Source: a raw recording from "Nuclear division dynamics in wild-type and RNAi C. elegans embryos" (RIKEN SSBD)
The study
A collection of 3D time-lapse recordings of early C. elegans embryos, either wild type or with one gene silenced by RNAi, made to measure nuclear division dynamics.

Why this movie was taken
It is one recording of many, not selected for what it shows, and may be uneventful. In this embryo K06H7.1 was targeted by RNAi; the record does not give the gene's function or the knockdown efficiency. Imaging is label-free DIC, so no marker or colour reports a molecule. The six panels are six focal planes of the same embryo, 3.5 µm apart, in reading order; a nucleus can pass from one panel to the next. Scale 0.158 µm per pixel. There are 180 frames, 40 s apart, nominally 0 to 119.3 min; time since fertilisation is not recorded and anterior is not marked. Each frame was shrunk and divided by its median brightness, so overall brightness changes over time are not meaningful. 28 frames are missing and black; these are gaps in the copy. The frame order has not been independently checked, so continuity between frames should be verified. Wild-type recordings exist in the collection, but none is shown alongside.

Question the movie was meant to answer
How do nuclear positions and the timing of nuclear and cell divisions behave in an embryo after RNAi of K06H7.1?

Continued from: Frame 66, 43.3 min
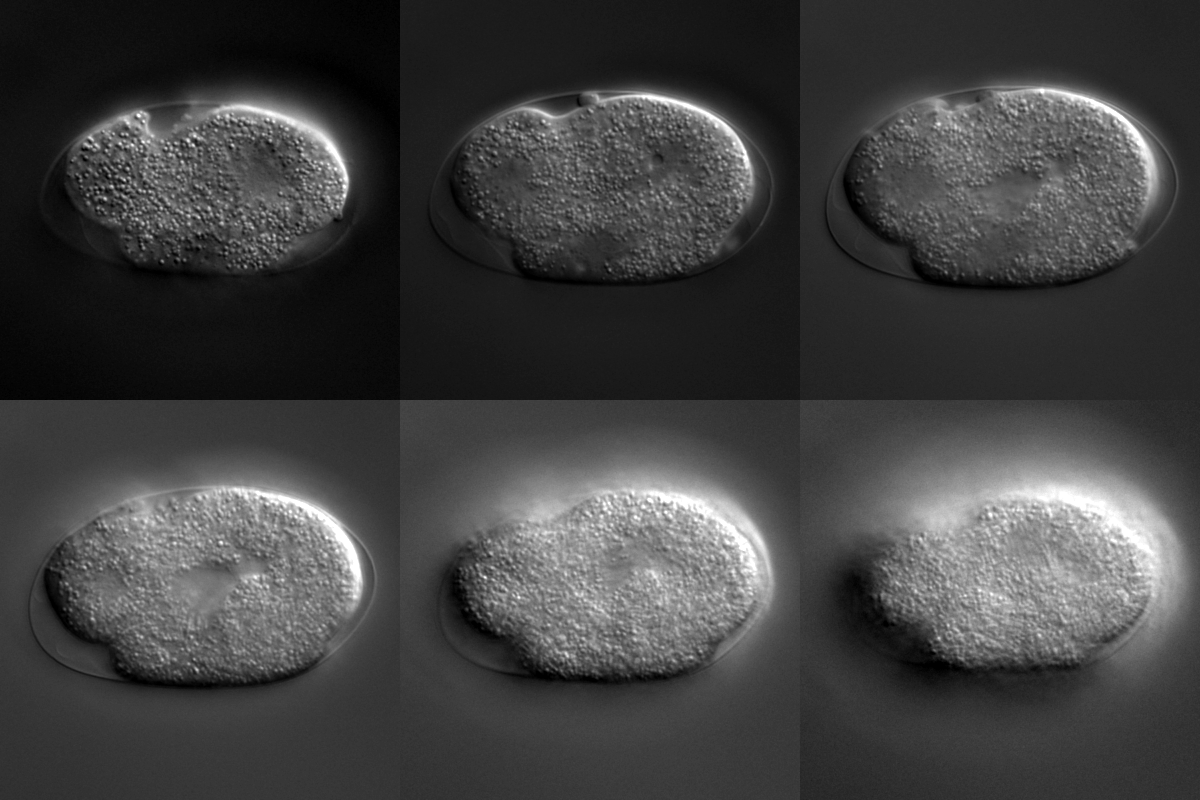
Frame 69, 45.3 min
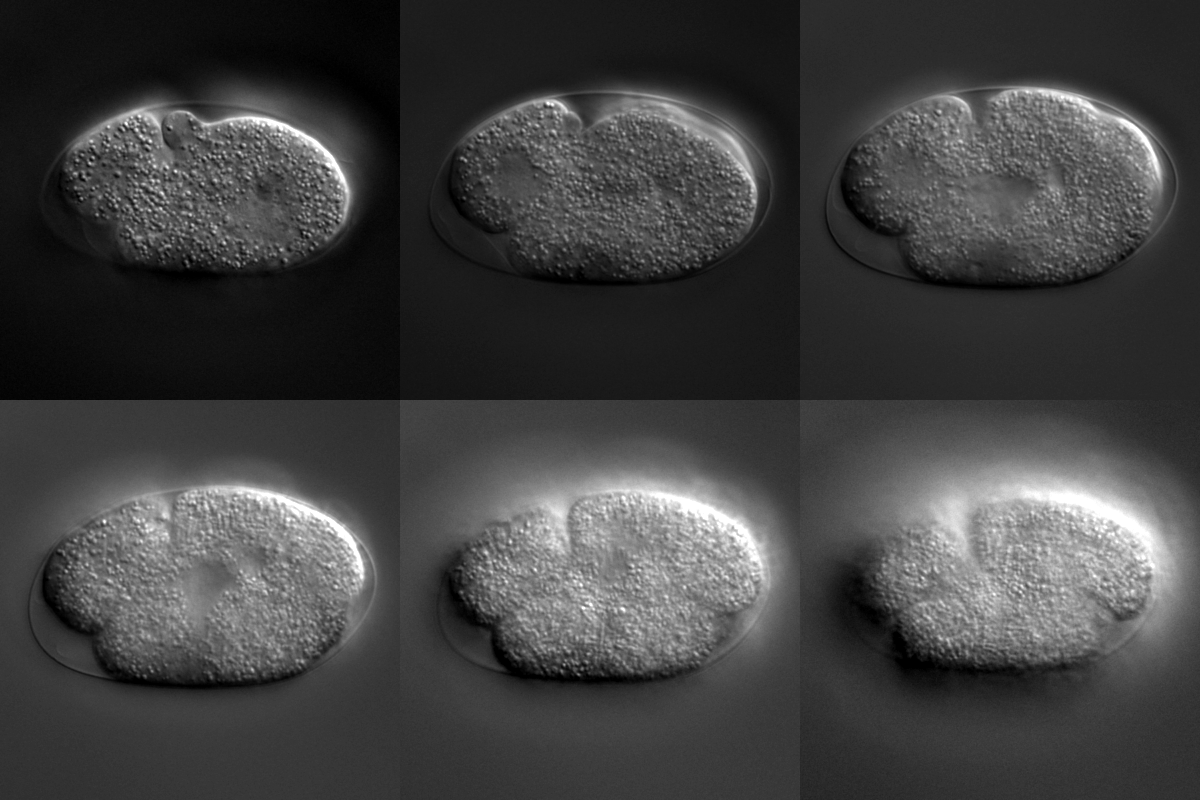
The embryo is attempting cytokinesis at several sites at once, as expected if more than two spindle poles share one cytoplasm. By 44.0 min the two anterior-flank indentations have become clefts. By 45.3 min the first cuts roughly a third of the way across in the deeper planes. A third notch then appears on the posterior flank, clearest in the two deepest planes.

These clefts lie roughly between three granule-poor regions: anterior, posterior and one flank. Each is probably an aster, with RhoA and actomyosin concentrating where neighbouring asters meet. This strengthens the multipolar interpretation, although a fourth pole could be hidden. The anterior clearing becomes rounder and more distinct, and the central clearing shrinks; both fit mitotic exit, but no nuclear envelope is resolved.

A smooth, granule-poor lobe bulges beside the first cleft in the uppermost plane, probably a cortical bleb or a polar body drawn inward. Granular cytoplasm still joins all the lobes, so the furrows could yet regress.

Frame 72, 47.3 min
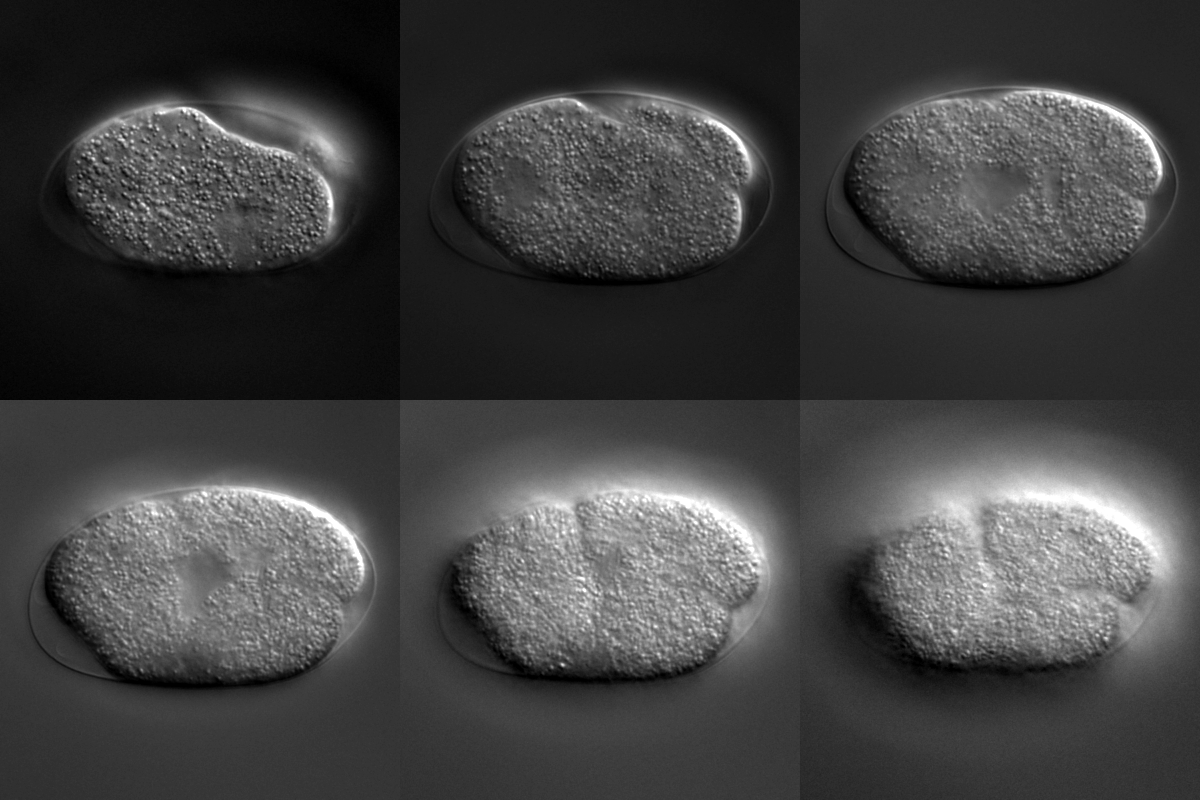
The embryo is redistributing its cleavage effort: one furrow fails while others persist or grow. The second anterior-flank cleft opens out by 46.7 min and is nearly smooth at 47.3 min. The first becomes shallow in the upper planes but persists as a narrow seam in the two deepest, where its sides may be pressed together. Meanwhile the posterior notch spreads upward into the mid-depth planes and deepens, running inward toward that seam in the deepest plane. Together they partly outline a lobe, but no continuous boundary encloses it.

RhoA activation probably weakens where aster or midzone signals no longer reinforce the cortex, while other furrows remain supported; without markers this is inference. Partial, competing furrows again favour a multipolar mitosis.

The central clearing looks broader and more rounded in mid-depth, perhaps a nucleus re-forming, though no sharp envelope is resolved; anterior and posterior clearings persist. The smooth lobe beside the first cleft flattens away, favouring a transient cortical bleb over a polar body. Cytoplasm remains continuous, so cytokinesis is unfinished.

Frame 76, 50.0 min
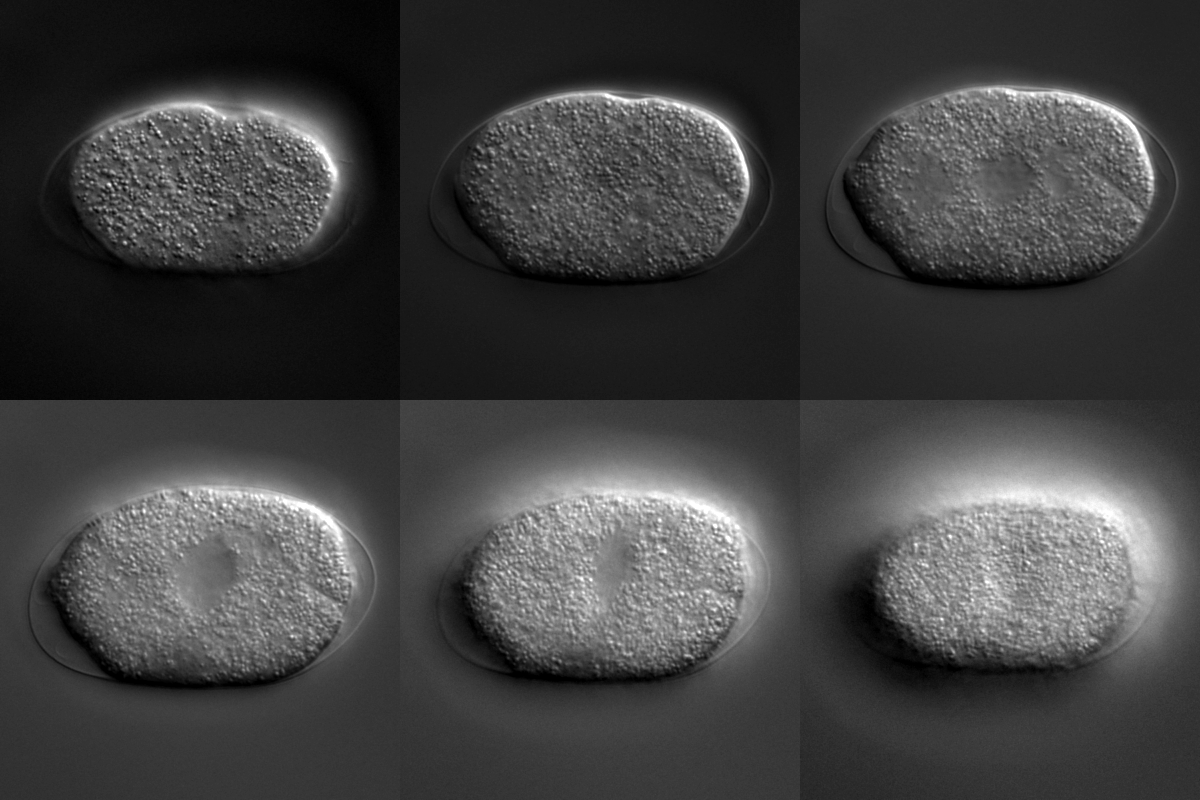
The embryo is abandoning cytokinesis for a second time, and its furrows regress as cortical contractility apparently falls. The long anterior-flank cleft shallows from 48.0 min and has almost gone from the deepest planes by 49.3 min, with granular cytoplasm filling its path. The broad dent in the uppermost plane also refills, leaving a small notch at 50.0 min. The posterior notch behaves differently: its mouth closes by 48.7 min, leaving a thin oblique seam in several planes, probably two membranes pressed together. The seam is shorter and fainter by 50.0 min and never crosses the embryo, so it is more likely retracting than sealing off a cell. Without a spindle midzone to sustain RhoA and stabilise them, ingressed furrows can retreat, but myosin or membrane defects could do the same.

Meanwhile the central clearing grows smoother and more oval across three planes, strengthening the case that a large nucleus is re-forming. The anterior clearing becomes fainter, perhaps as its aster shrinks at mitotic exit. Chromosome number and segregation remain unknown.

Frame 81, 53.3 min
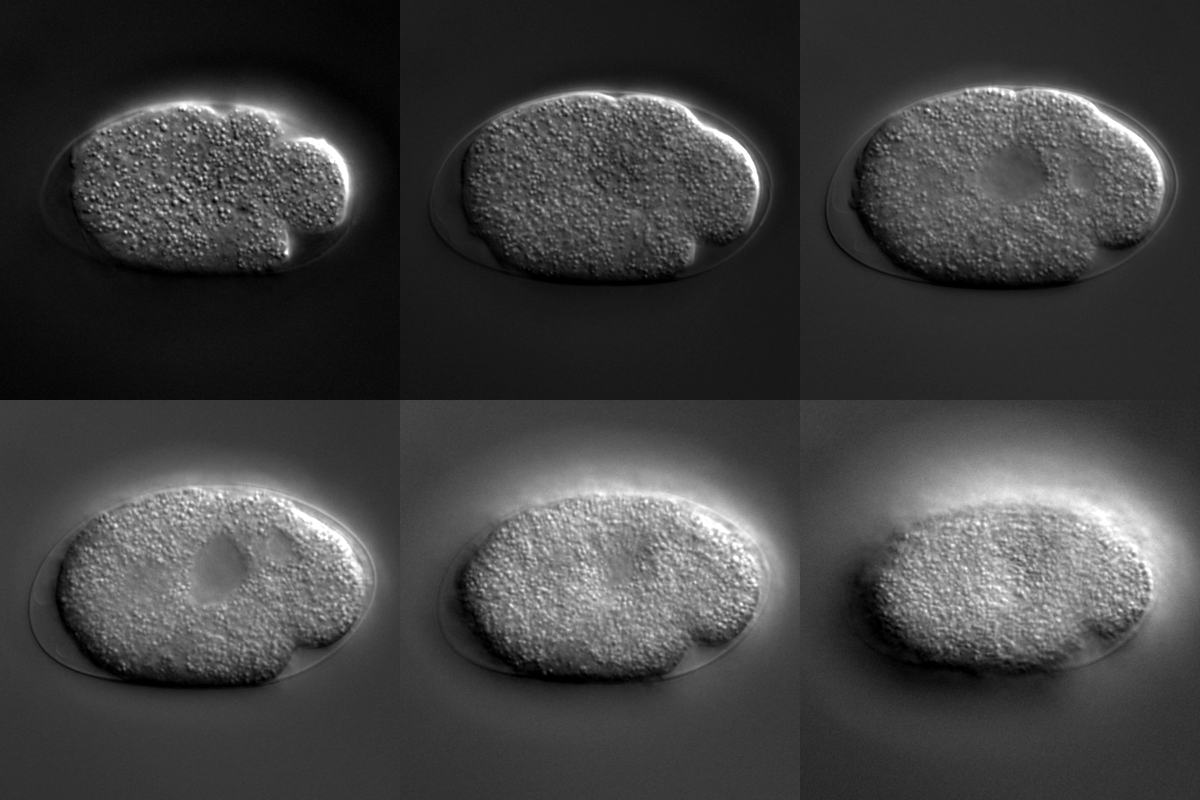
The embryo's cortex contracts again while a nucleus is re-forming, so the loss of contractility I inferred at 50.0 min was only a brief lull. The old posterior seam fades by about 51.3 min as that flank flattens. A new notch then opens there, first in the uppermost plane, and deepens quickly into a cleft through most planes by 53.3 min. An opposing indentation appears in the upper planes, narrowing the neck to roughly half the embryo's width and pushing a rounded posterior lobe into the eggshell gap. Granular cytoplasm still fills the neck, so no cell has been sealed.

Meanwhile the central nucleus becomes rounder and sharper in the middle planes, supporting interphase re-entry. This probably makes the constriction a pseudocleavage-like actomyosin contraction, though a late cytokinetic attempt guided by a posterior aster remains possible. A small clearing just posterior to the nucleus could be that aster or a second nucleus; no nucleus is resolved in the lobe.

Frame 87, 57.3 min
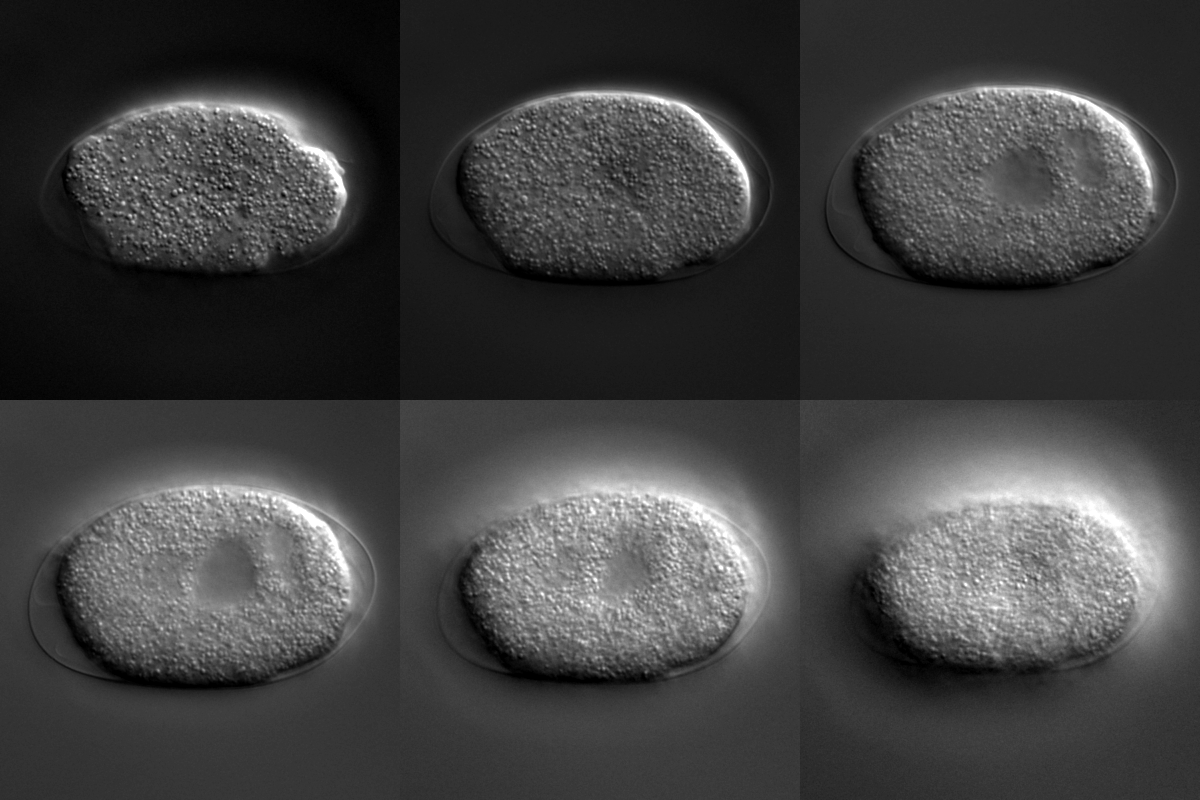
The embryo relaxes its posterior constriction without dividing, a third episode of contraction that fails to make separate cells. The deep cleft persists through 54.0 min, begins opening by 54.7 min and is nearly smooth in most planes by 57.3 min. The former lobe merges back into the shared cytoplasm, leaving only a shallow step in the uppermost plane. This reversal fits falling actomyosin contractility during interphase and weakens the case for a late cytokinesis, although an unsupported furrow could regress the same way.

The large nucleus stays distinct across three middle planes. The clearing posterior to it enlarges and becomes better outlined in two of them, favouring a second, growing nucleus over a shrinking aster, though its envelope is not sharp enough to decide.

As the lobe retracts, the embryo shortens by about 5%, and the posterior eggshell gap widens. A posterior gap also opened before the second mitosis, but here lobe retraction alone could explain it; no nuclear envelope breakdown is visible.

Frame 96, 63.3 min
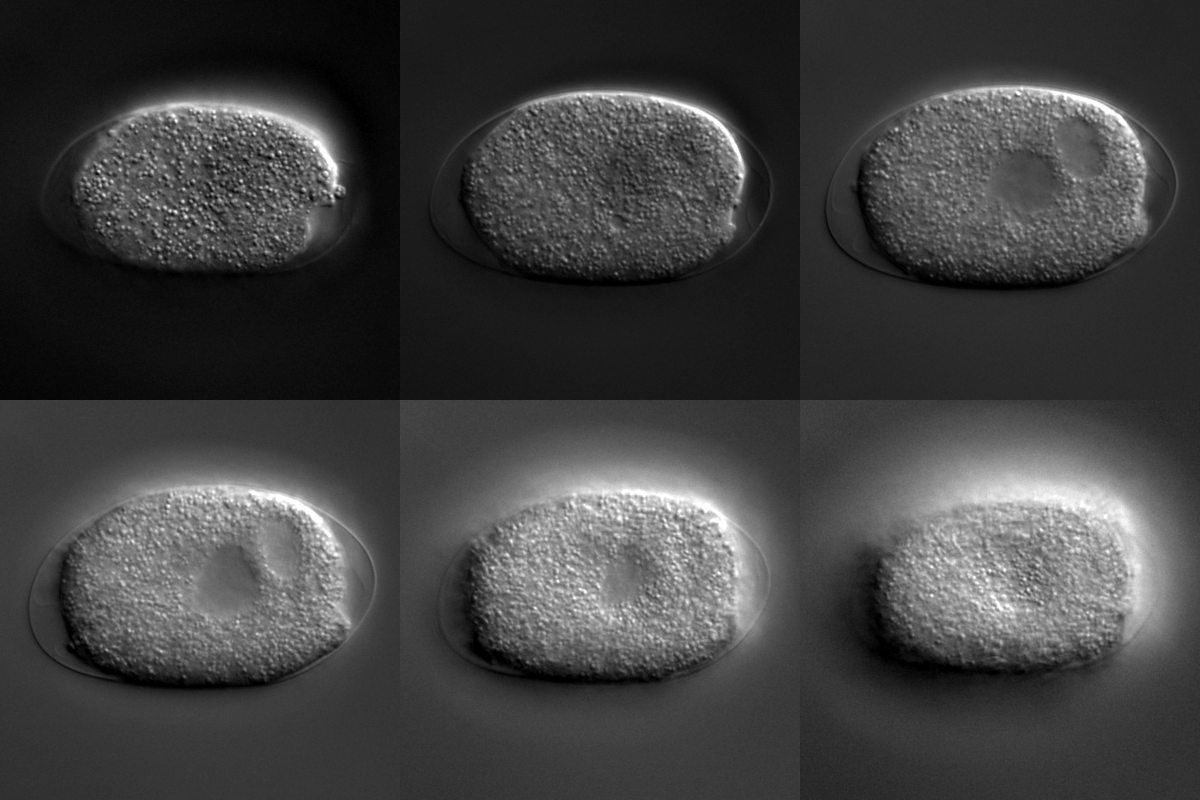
The embryo is in its third interphase as a single cell with at least two nuclei. The clearing posterior to the large nucleus becomes rounder and sharply outlined, mostly between 60.0 and 63.3 min, settling my earlier doubt: it is a nucleus, not an aster. Nuclear import probably swells it as the envelope smooths, though its clearer edge could partly reflect a shift into focus. The large nucleus stays near the centre and grows little, if at all. Their unequal sizes would fit uneven chromosome or membrane sharing after a multipolar mitosis, but chromatin is invisible.

The nuclei stay close together without the joint movement seen before the second mitosis, and neither shows envelope breakdown.

The step left by the old cleft smooths by about 61.3 min. By 63.3 min the posterior end flattens and ruffles, with a small notch and granular protrusion, and the outer planes shorten slightly. Residual or renewed local actomyosin contraction is likely; no cleavage furrow crosses the embryo.

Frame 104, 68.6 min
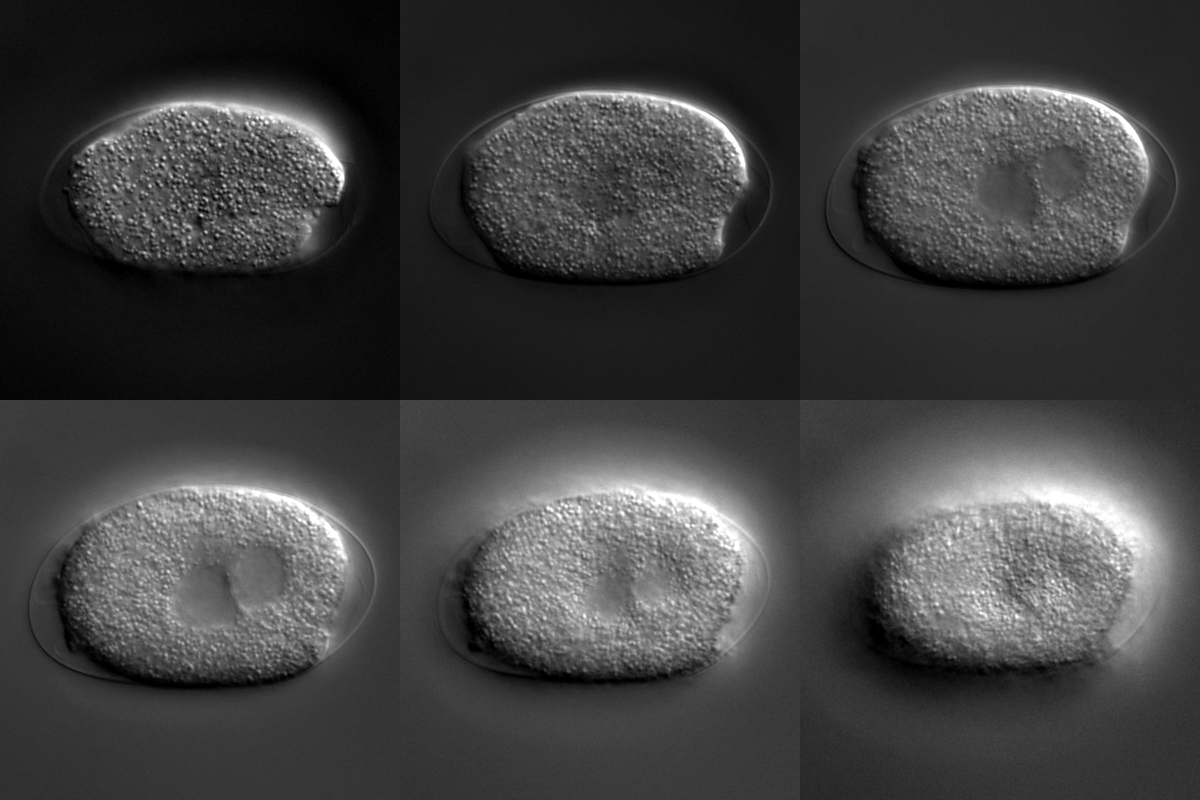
The embryo draws its two nuclei together, probably preparing for a third mitosis. The posterior nucleus moves inward and toward the midline by roughly a tenth of the embryo's length in all, mostly after 65.3 min, and also appears deeper. By 68.0 min it abuts the large nucleus, which shifts slightly anteriorly toward mid-embryo. Dynein acting on centrosomal microtubules probably pulls the nuclei together and centres them, much as wild-type zygotes gather their pronuclei. Passive cytoplasmic flow fits less well, because the posterior nucleus travels further than its neighbour.

The posterior nucleus stays round and distinct, now nearly matching the large one in the middle planes, so their earlier size difference partly reflected depth or growth. The large nucleus becomes angular where they meet, perhaps deformed by contact or an intervening aster. Neither shows clear envelope breakdown.

The cortex remains locally contractile: the posterior protrusion is resorbed while the notch widens into a concave dent in the upper planes. An anterior-flank indentation fluctuates in the uppermost plane, but no furrow partitions the cytoplasm.

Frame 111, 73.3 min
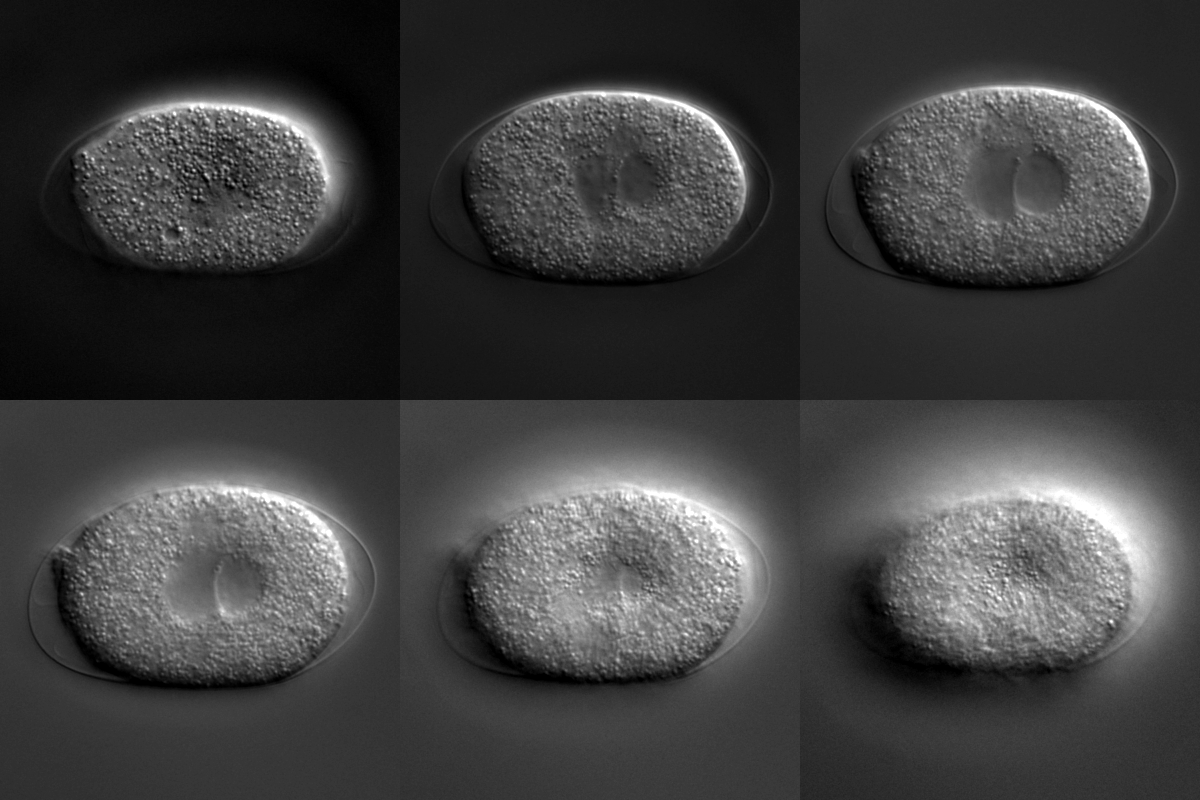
The embryo packs its two nuclei tightly together and appears to be close to its third mitosis. The posterior nucleus advances another 5-10% of the embryo's length and comes into line with the large one, so by 72.0 min they share a broad contact and by 73.3 min sit near mid-embryo. Both now reach one plane higher and fade from the deeper planes, so the pair has probably risen together. Dynein pulling on shared asters would explain this joint centring, as proposed for the earlier approach.

The posterior nucleus stays round and bulges into its neighbour, with a sharp line still separating them; they have not fused. The large nucleus has a less regular outer edge, continuous with granule-poor patches on its flanks. These may be growing asters or early envelope weakening, but breakdown is not established.

The posterior dent is gone by 72.0 min and the cortex rounds up, leaving only a small anterior bump. More uniform cortical tension before mitosis is plausible; no furrow is present.

